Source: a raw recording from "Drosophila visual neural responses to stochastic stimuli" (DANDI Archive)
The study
The authors image neurons of the motion-detection circuit in the optic lobe of living Drosophila during visual stimulation. They alter ion channel expression in single cell types to ask how the timing of excitatory and inhibitory inputs relates to the speed tuning of the direction-selective T4 (light-edge) and T5 (dark-edge) cells.

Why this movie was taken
By its label it is a genetic control, a female carrying a cac RNAi transgene (cac encodes a calcium channel) with no target cell type. T4 and T5 express GCaMP6f, brighter when calcium rises; two-photon imaging, 930 nm excitation. Left: fluorescence, fixed contrast. Right: dF/F against each pixel's 25th percentile in this clip, black -43.4% to white +425.8%; dim pixels damped. Four raw frames are averaged per movie frame, about 0.31 s apart, 0 to 59.69 s (assuming 13 Hz; the series header says 3 Hz). Only raw frames 1-780 of 12762 are shown. Scale and orientation are not recorded. The session included sine-wave gratings, but stimulus type and times in this clip are not stored. Stored frames appear already motion-corrected, so black margins and jumps may occur; stripes or uniform flicker are probably stray stimulus light. No structures are labelled.

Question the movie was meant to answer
In this control fly, does calcium in T4 and T5 neurons change during the session, and if so where and when?

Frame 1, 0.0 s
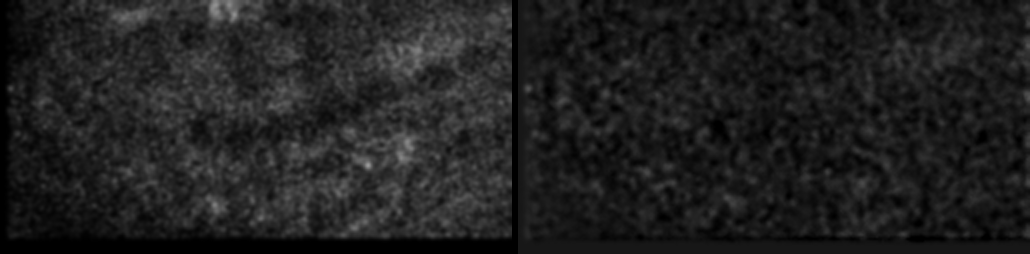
T4 and T5 neurons are the first strongly direction-selective cells in the fly's motion pathway. From other work, T4 dendrites collect light-edge signals in the medulla and T5 dendrites collect dark-edge signals in the lobula. Each cell combines excitatory and inhibitory inputs from neighbouring points in space, with different delays, so that motion in its preferred direction depolarizes it most. Voltage-gated calcium channels then open, and GCaMP6f brightens as calcium enters. Their axons end in four lobula plate layers, one per cardinal direction, so a moving grating should drive some layers and spare others. The study asks how input timing sets speed tuning. In this control the cac RNAi has no target cell type, so calcium channels should be intact and the responses should serve as the reference.

At the start the neurons look close to rest. Baseline GCaMP outlines diffuse neuropil, probably bands of T4/T5 processes either side of a dimmer oblique strip, with a few brighter spots that could be axon terminals or simply denser expression. The dF/F map holds only fine grain near baseline, including in the close-up, with no layer or cluster standing out. Which neuropil or layer this is cannot be settled from one frame.

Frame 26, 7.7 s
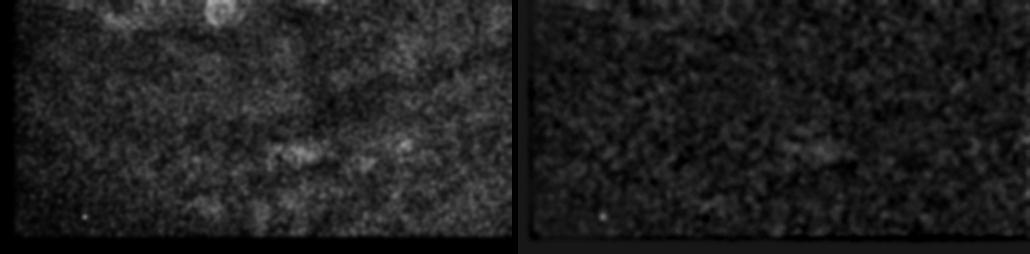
A small group of T4/T5 processes, in the band just beside the dimmer oblique strip, has a brief calcium rise while most of the neuropil stays near baseline. GCaMP there is unremarkable at 2.5 s, clearly brighter at 3.7 s in both raw signal and dF/F, back near baseline by 5.2 s, then weakly raised again at the same place at 7.7 s. A fainter patch deeper in the same band at 5.2 s is closer to the noise.

Return to one site, with neighbours unchanged, favours real calcium entry over stray stimulus light, though slight focus shifts could contribute. Probably a few neighbouring cells, which view adjacent points in space, were depolarized together, opened calcium channels, then cleared the calcium within seconds. Local contrast change or spontaneous activity could both do this; no whole layer lights up as a wide grating should make it do.

The brightest spot noted earlier now looks ring-like, so it may be a cell body with a GCaMP-poor nucleus rather than a terminal.

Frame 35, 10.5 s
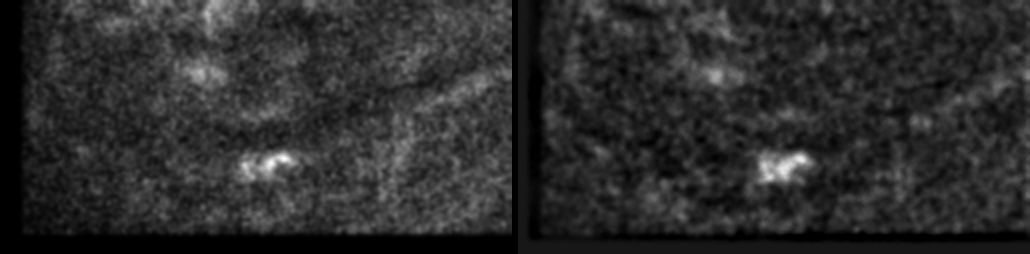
Calcium rises strongly in a small group of T4/T5 processes beside the oblique strip, close to the site that rose weakly before. The patch is weak at 8.0 s, jumps by 8.6 s to more than twice its 8.3 s dF/F, peaks near 390% around 9.5 s and is still near 345% at 10.5 s. Over these seconds it changes from a hook to a broader, bent shape, so neighbouring processes probably join and leave the active group.

The brain moves too: from about 9 s the whole neuropil slides together by roughly 1% of the field's length, the ring-like cell body loses its dark centre and a line sharpens along the strip's edge. The patch was already bright before most of that slide, and the resting neuropil still matches once realigned. Movement therefore cannot explain the rise, though a slight depth change may tint its size.

A second, weaker patch emerges across the strip from about 9.2 s. The background also lifts across the field from about 8.3 s, probably stray stimulus light; other control flies become active within about a second or two of this time, so visual drive is likely. No whole layer responds.

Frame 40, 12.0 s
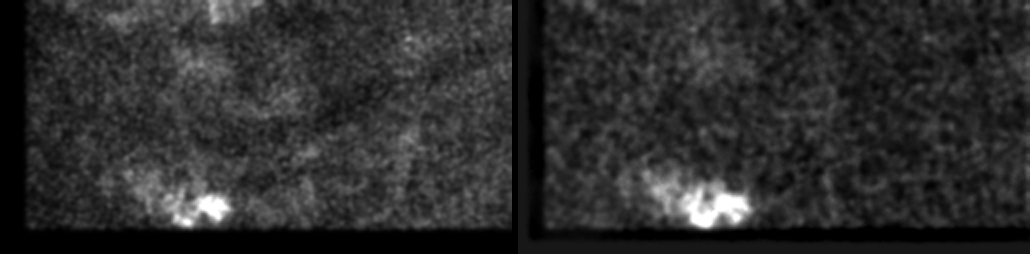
A wave of calcium entry now travels through neighbouring T4/T5 processes. The patch beside the oblique strip fades by about 11.1 s as a separate spot lights at the far end of the imaged band. Activity spreads along a curved path by 11.4 s and forms a large cluster farther along by 11.7 s. By 12.0 s the leading part is brightest, near the top of the dF/F scale, while the processes behind it dim. The front covers roughly a quarter of the field's length each second.

T4/T5 arrays are retinotopic, so a moving edge or bar would recruit adjacent columns in turn, each opening calcium channels and then clearing calcium. That probably explains the sequence: stimulus times for this clip are not stored, but three other control flies show a wave crossing the same way at about the same clip time, which spontaneous activity would not predict. The neuropil itself shifts by only about 1% of the field, so drift cannot carry the signal this far; the line along the strip fades, so a small focus change may still add to it.

T4 and T5 cannot be told apart here.

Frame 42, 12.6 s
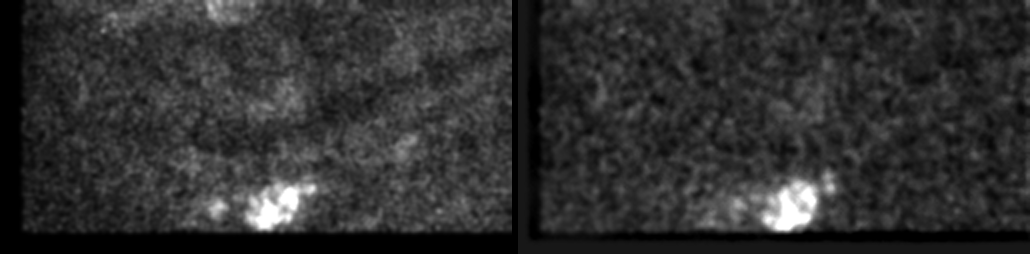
The calcium wave keeps advancing by handing over from one group of T4/T5 processes to the next, rather than as a bright object sliding through the tissue. One compact process, part of the leading cluster at 12.0 s, stays bright in the same place at 12.3 s while a hook-shaped group lights up just ahead. By 12.6 s that process is only a weak remnant, and the group ahead has become the brightest cluster, with a small new spot beyond it, closer to the oblique strip.

Each site probably receives a brief depolarization as a moving edge or bar crosses its part of visual space, then clears its calcium. The fall within about 0.3 s suits GCaMP6f if the 13 Hz timing is right. Fixed sites switching on and off while the surrounding neuropil stays near baseline strengthen the case for travelling activity over brain movement. A single narrow front fits a local stimulus better than a wide grating.

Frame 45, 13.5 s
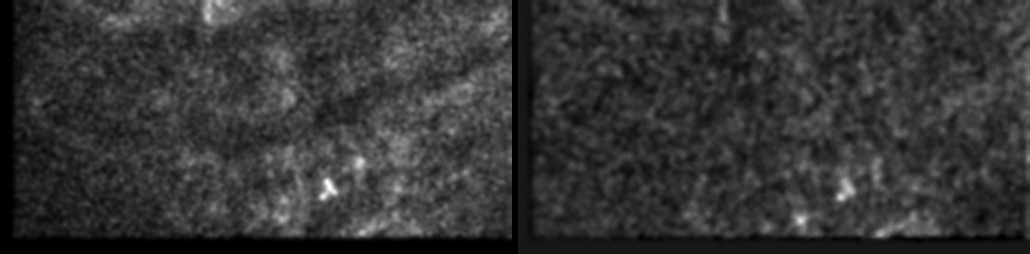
The calcium wave keeps stepping along the band of T4/T5 processes, but fewer and fewer cells are caught in this plane. The small spot that had just appeared at 12.6 s grows into a bright group by 12.9 s, while the large cluster behind it collapses to one compact process. At 13.2 s a further, weaker group lights beyond, and by 13.5 s all three sites are fading where they stand. The strongly active area shrinks about sevenfold between 12.6 and 13.5 s.

The fixed positions again support sequential recruitment. Smaller, dimmer groups could mean weaker drive, or an edge entering columns whose processes lie partly outside the plane; a pause in the signal is therefore not proof that the edge has stopped. The remnants last about 0.6 s, so calcium clearance and GCaMP6f decay are less uniformly fast than my last note implied.

A streak at the neuropil's edge at 13.5 s is not clearly activity: the line along the strip and the probable cell body sharpen too, as the tissue starts to shift.

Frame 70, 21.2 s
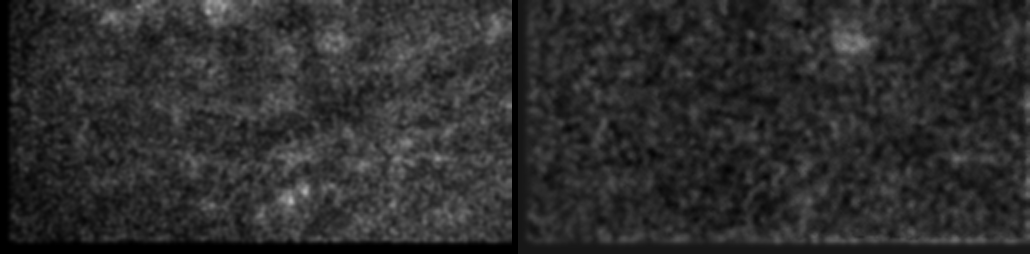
The travelling wave completes its crossing, then a compact pair of T4/T5 processes stays bright in place. At 13.8-14.2 s a new cluster lights beyond the fading sites, reaching about 300% dF/F, and by 14.5 s activity sits at the opposite end of the band from where the wave began. The sequence from 11.1 to 14.8 s thus spans nearly the whole imaged band, as an edge crossing much of the visual field would predict. The tissue shifts slightly at 13.8-14.5 s, and the streak at the neuropil's edge lengthens into a band, so refocusing may add to these last groups.

The pair is weakly visible at 16.0 s, strong from 16.3 s, near 400% at 17.8 s, weaker at 20.0 s and near baseline by 21.2 s. Its two lobes keep their place while the resting neuropil stays aligned, so this is about four seconds of prolonged or repeated calcium entry in a few cells. Sustained local drive or spontaneous firing could explain it; a slow focus change is less likely.

A rounded patch across the oblique strip flashes at 20.9 s, as the pair fades, and is still raised at 21.2 s. It could be a terminal cluster in a separate layer.

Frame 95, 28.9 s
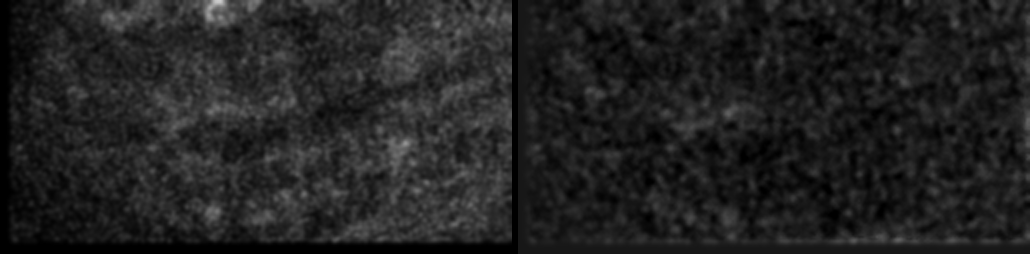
A second calcium wave crosses the T4/T5 band in the same direction as the first, about 12.3 s later. The rounded patch across the oblique strip fades by about 23 s. At 23.4 s a cluster lights at the end of the band where the first wave began; activity then steps through the deep part of the band at 24.0-24.6 s, forms a row of sites along it by 24.9-25.2 s and reaches the opposite end by 25.5-26.2 s, with sites behind dimming in turn. It keeps to much the same path and speed but engages less tissue.

Three other control flies also show a wave in their matching direction at this clip time, so a moving edge is the likely cause. A second edge of opposite contrast could drive the T4 or T5 partners of the first cells, but that is a guess. At 25.2 s a diffuse arbor is joined by a thin neurite to a bright swelling, so calcium probably rises along connected parts of the same cells. The tissue slides and the ring-like body blurs from 24.9 to 26.5 s, which may alter amplitudes.

At 27.4-27.7 s patches across the strip and a spot deep in the band brighten separately, and by 28.9 s all are near baseline.

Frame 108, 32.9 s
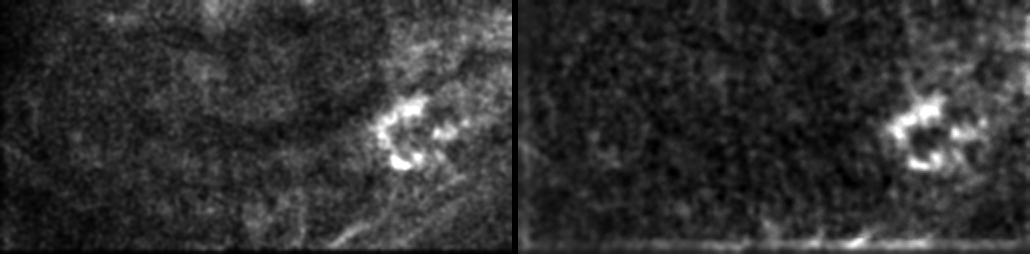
T4/T5 processes stay mostly quiet for about three seconds, then a large group beside the oblique strip becomes active abruptly. First, one compact process deep in the band, the spot already active at 27.7 s, rises at 29.2-29.5 s, is nearly back to rest by 30.2 s and rises as strongly again at 30.5 s. Repeated brief calcium entry in one fixed terminal or small neurite fits.

The large group is near baseline at 32.3 s, shows as scattered swellings at 32.6 s and by 32.9 s forms a C-shaped cluster around a GCaMP-poor centre, near the top of the dF/F scale, with weaker signal spreading beside it. Strong calcium entry into several neighbouring arbors is the best explanation. The brain moves as well: the whole neuropil slides together by about 1% of the field, the ring-like body blurs and fibre-like streaks sharpen at the neuropil's edge. Once realigned, however, the resting neuropil still matches, so movement may distort amplitude but hardly creates the C.

The background lifts across the field at the same moment, as it did at about 8.3 s, and other control flies also become active within a second. A new bout of visual stimulation is therefore likely. The C lies at the end of the band where the earlier waves finished.

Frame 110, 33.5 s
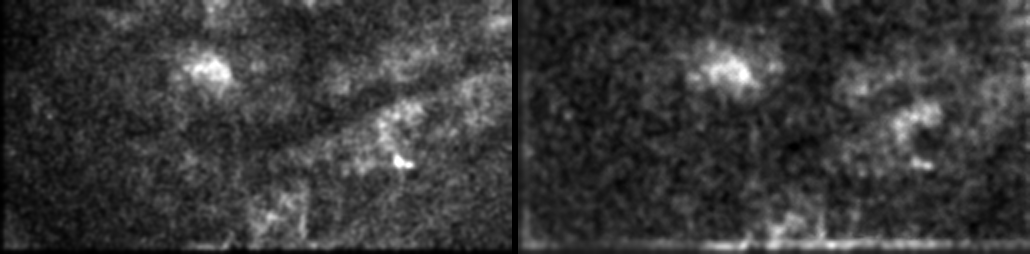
Calcium probably falls in the C-shaped group of T4/T5 processes while a separate group across the oblique strip becomes active. By 33.2 s the C has thinned to a sharp, bent neurite linking its upper arm to the lower swelling, and by 33.5 s most of it has dimmed in place. The lower swelling stays bright in raw signal but only moderate in dF/F, so it is probably rich in GCaMP even at rest.

The patch across the strip is weak at 32.9 s, diffuse at 33.2 s and near 400% dF/F at 33.5 s, with small satellites around it. It lies about where the weaker patch rose at 9.2-10.5 s, so the same cluster of arbors or terminals has probably been driven again. A third, weaker group brightens deep in the band on the same side as the C.

The tissue is still shifted sideways and the streak at the neuropil's edge fades, so refocusing may contribute, but it would not lift this patch so far above its surroundings. Activity on both sides of the strip suggests that one stimulus drives more than one layer or cell group. No chain of active sites joins the C to the patch.

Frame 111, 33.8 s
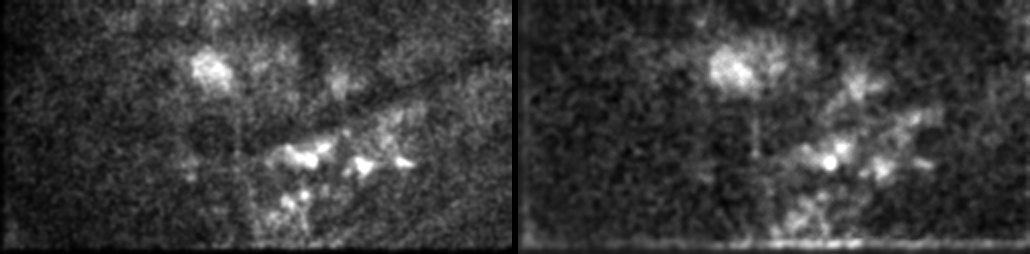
Calcium rises in a new row of T4/T5 swellings beside the oblique strip, next to the fading C-shaped group. Sites near baseline at 33.5 s form several bright foci by 33.8 s, the strongest near the top of the dF/F scale, while the C's upper arm dims and its lower swelling persists in place. These compact foci joined by weaker signal could be terminals or varicosities of neighbouring cells. The step from the C to its neighbours looks like sequential recruitment.

Across the strip, the patch active at 33.5 s stays bright and becomes rounder, and a second, weaker branched patch strengthens nearer the new row. A thin fibre now runs from below the round patch across the strip toward the band, and the deep group there is brighter too. It could be a neurite carrying calcium between active layers, but that it joins these groups is a guess.

The background matches rest least well in these frames, partly because so many processes are active, so a focus change may exaggerate some of the rise.

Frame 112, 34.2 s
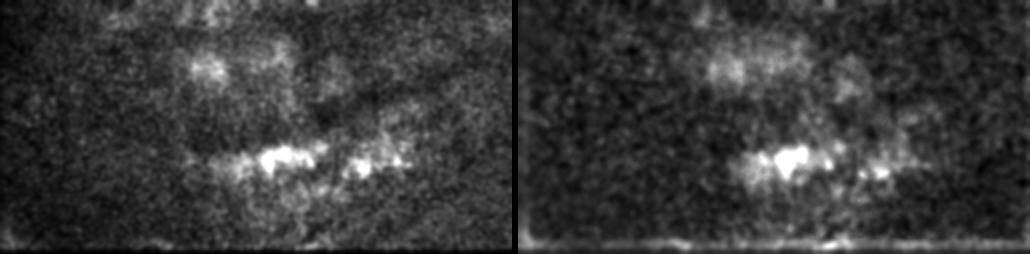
The calcium rise is stepping along the band of T4/T5 processes, farther from the fading C-shaped group. The two brightest swellings at 33.8 s shrink to weaker remnants in the same places, while their neighbours, only faintly raised then, become a large cluster at the top of the dF/F scale. A weaker, diffuse group has also appeared just beyond. This handover between fixed sites resembles the earlier waves and cannot come from the small sideways drift.

This wave runs the opposite way, back toward the end where the first two began, and it keeps to processes close to the oblique strip, whereas those two ran through the deeper part of the band. A moving edge or bar that depolarizes adjacent retinotopic columns would explain the steps. Separate tracks for opposite directions are what layered, direction-selective T4/T5 terminals should give: in other work each lobula plate layer receives cells tuned to one cardinal direction [PMC7069908].

The C's lower swelling stays bright, and across the strip the rounded patch dims, as does the branched one. The thin fibre nearly vanishes, through calcium clearance or defocus.

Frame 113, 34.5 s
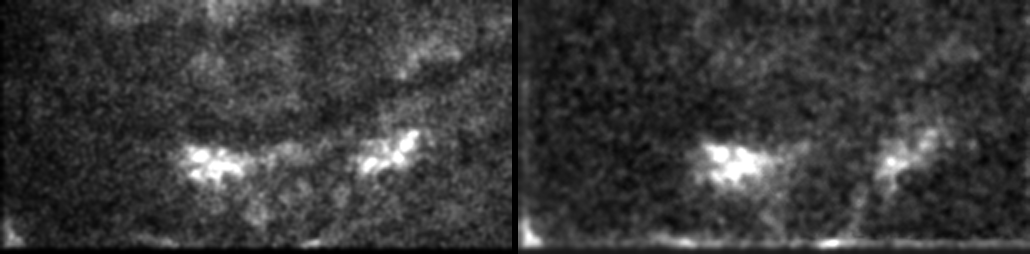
The calcium wave takes another step along the band of T4/T5 processes, away from the C-shaped group. The diffuse, weakly raised group just beyond the 34.2 s peak is now a tight cluster of bright swellings at the top of the dF/F scale, and recruits neighbours farther out that were near baseline. The previous peak has collapsed to a faint trail in place. This supports adjacent retinotopic columns being depolarized in turn, probably by a moving edge or bar; the swellings, separated by dimmer gaps, could be individual terminals or varicosities.

The C's site does not simply keep fading: its lower swelling persists and a chain of swellings beside it, angled toward the strip, brightens to about 360% dF/F. The neuropil has just slid back to its resting position, so renewed calcium entry behind the front now looks more likely than movement, though a small depth change cannot be excluded. A weaker streak also appears across the strip. The rounded and branched patches there have nearly gone, probably mainly through calcium clearance.

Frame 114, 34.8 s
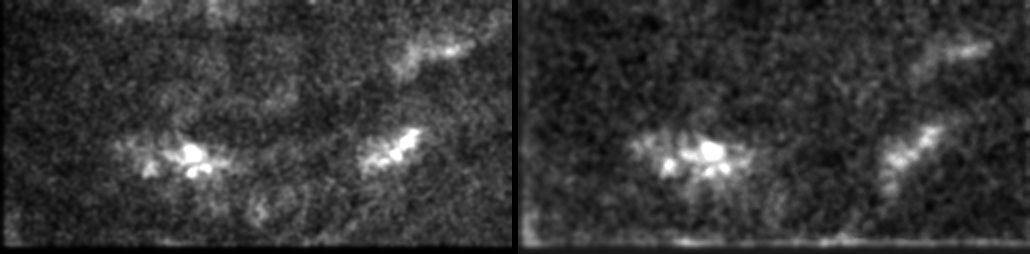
The calcium wave moves another step along the band of T4/T5 processes with little loss of strength. Most of the swellings on the trailing side of the 34.5 s cluster drop to faint remnants. A swelling at or next to the cluster's leading side is now the brightest, still at the top of the dF/F scale, with two smaller foci beside it. Farther out, a compact spot and a diffuse patch rise from near baseline. The handover probably still reflects columns depolarized in turn, with calcium clearing behind; the strongly active area in this stretch of band is almost unchanged from the last step, so the drive is not yet fading.

The group beside the C's site behaves differently: its angled chain stays bright and its dF/F falls only modestly, while sites in the wave rise and collapse within two or three frames. Across the strip, the streak brightens to about 240% and lengthens. The neuropil now lies at its resting position, so sustained or renewed calcium entry is the better explanation for both, perhaps in linked columns, although GCaMP-rich neurites entering at a slightly different depth are not excluded.

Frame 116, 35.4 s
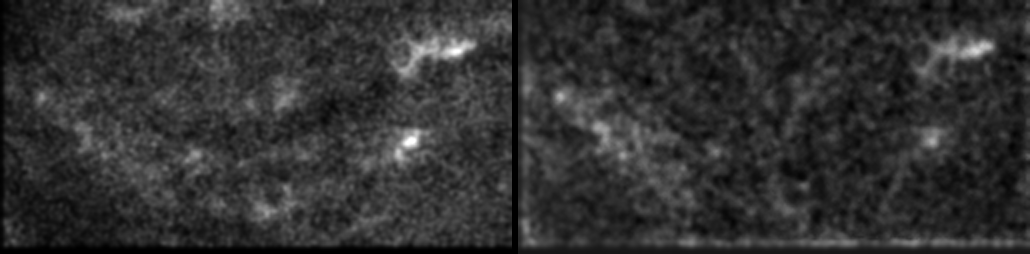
The calcium wave nears the far end of the band of T4/T5 processes and weakens. By 35.1 s the 34.8 s peak has collapsed in place to weak remnants, and the diffuse patch beyond it has become a compact bright focus, with a fainter branching trail beside it. By 35.4 s these sites are near baseline, and a weak, diffuse rise extends farther out, ending in a small spot. The order is unbroken and the neuropil is at its resting position, so this is most simply the front recruiting its next columns more weakly, as the drive fades or the responding processes leave the plane.

Beside the C's site, the angled chain shrinks to one swelling, bright in raw signal but modest in dF/F. Its fall suggests calcium clearance from an arbor that is GCaMP-rich at rest.

Across the strip, the streak stays bright, near 300% dF/F, and now joins a small ring at its inner end, perhaps a cell body with its neurite. With the tissue steady, prolonged calcium entry is likely there, though the sharper ring leaves room for a small focus change.

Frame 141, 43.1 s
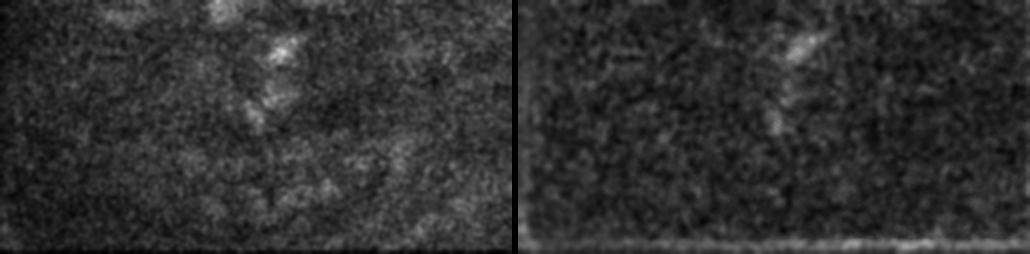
The wave reaches the far end of the T4/T5 band and ends there. At 35.7 s a compact spot brightens to about 300% dF/F at the same place where the first wave started at 11.1 s, and by 36.3 s it is near baseline. The return wave therefore crossed nearly the whole imaged band in about three seconds, as an edge moving the opposite way would.

Activity is then confined to small groups across the oblique strip. The streak there stays bright until about 37.5 s, some three seconds in all; by 37.8 s it is fading while a spot farther out, at the field's edge, has brightened. In dF/F both are near baseline by 39.4 s. The neuropil stays close to its resting position, so calcium clearance is the simpler explanation.

A second group, farther along on the same side, begins as a tail near the strip at 39.4 s. By 40.6 s it has an upper patch as well. The tail weakens at 41.8 s while the patch persists, then both are raised at 43.1 s, when the patch peaks near 220%. Several seconds of modest calcium entry in connected or neighbouring arbors is plausible. Sustained local drive or spontaneous activity would fit better than an edge crossing columns.

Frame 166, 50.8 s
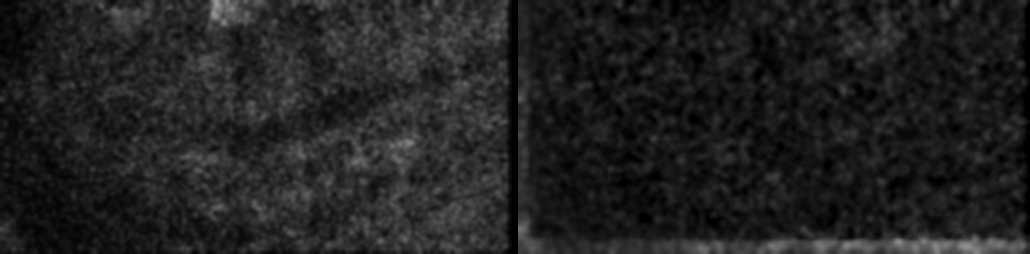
A fourth calcium wave crosses the T4/T5 band, again in the return direction and about 12.3 s after the third, then the system returns close to rest. The arbors across the oblique strip fade by about 44.9 s as a small cluster brightens at the end of the band where the C-shaped group lay. By 46.2 s processes on both sides of the strip are active; the front then steps along the band close to the strip at 46.5, 46.8 and 47.1 s, peaks around 47.1-47.4 s and reaches the far end by 47.7-48.0 s. Three other control flies show the matching wave at this time, so a moving edge is the likely cause. This wave keeps to the track of the third, not the deeper one of the first two, which supports separate layers for opposite directions.

Behind the front, a compact group beside the strip, close to the one active at 9-10 s, lights at 47.4 s, stays bright until about 48.6 s and fades in place. The neuropil is then at its resting position, so this is calcium entry.

Movement at 46.2-46.5 s may distort amplitudes, and curved fibres appear near the neuropil's edge from 47 to 49.5 s. By 50.8 s only a faint patch remains across the strip.

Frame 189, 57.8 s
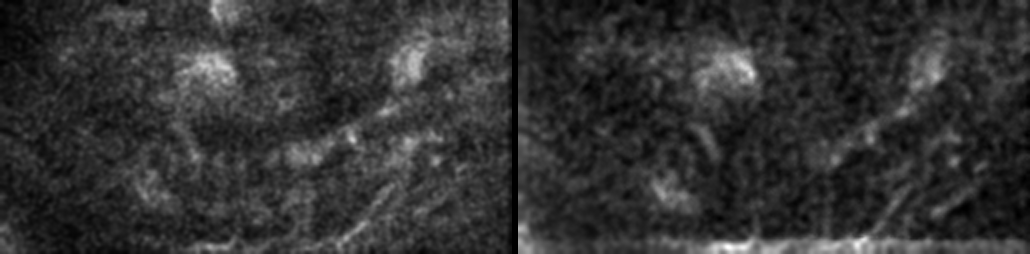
The T4/T5 population stays near rest for about six seconds, apart from one brief, weak rise in the band at 52.6 s, then many separate structures become active between 56.9 and 57.8 s. Through 56.6 s the familiar diffuse bands persist and dF/F remains near noise level, so the quiet is unlikely to mean merely that the usual neuropil has left focus.

A small branched group lights at 56.9-57.2 s. By 57.8 s an arch-shaped patch near the ring-like cell body reaches about 300% dF/F, a short curved neurite appears, and a thin, beaded process runs along the strip toward a second bright patch, while fibres sharpen at the neuropil's edge. The arch lies where patches rose at about 10 and 33.5 s.

The background lifts at about 56.8 s, roughly 24 s after the lift at 32.5 s and 48 s after the one at 8.3 s, and other control flies become active around the same time. A new bout of stimulation is therefore the likely trigger. The resting neuropil stays aligned with its quiet-period pattern, so calcium entry probably explains the patches. The sharp fibres could still be GCaMP-filled neurites brought in by a small depth change. No handover between sites is visible yet.

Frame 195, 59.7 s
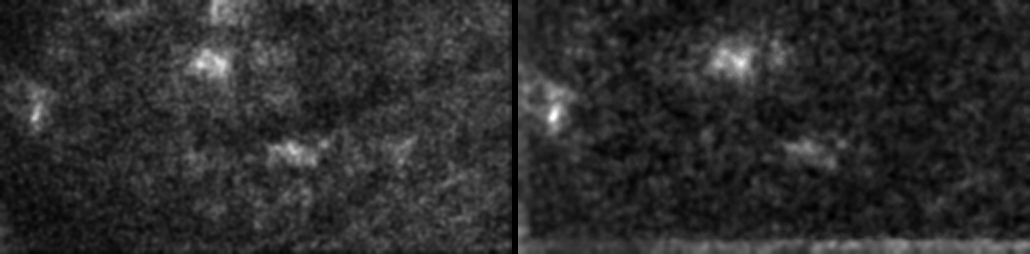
Calcium rises and clears in a compact group of T4/T5 swellings beside the oblique strip while an arch-shaped patch across the strip stays active. The swellings lie at the end of the beaded process farthest from its bright patch. They strengthen from 58.2 s, hold near 370% dF/F from 58.5 to 59.1 s and fall to about 160% by 59.7 s, without moving. This is the site that was active at 47.4-48.6 s, and close to the patch of 9-10 s. Meanwhile the beaded process, its bright patch and most edge fibres fade, through calcium clearance or by leaving focus. Because this group strengthens as its neighbours vanish, in aligned tissue, calcium entry is the best explanation.

The arch-shaped patch near the ring-like cell body stays raised throughout, strongest around 58.5-58.8 s, then contracts. Such sustained activity in place suits prolonged drive or repeated firing better than a passing edge.

At the neuropil's far end, a spot just detectable at 59.4 s is bright by 59.7 s, at the place where the first wave began at 11.1 s. As then, it follows a bright group beside the strip and a patch across it, so the opening sequence is probably repeating after about 48.5 s. The clip ends before a second site could show whether a wave follows.

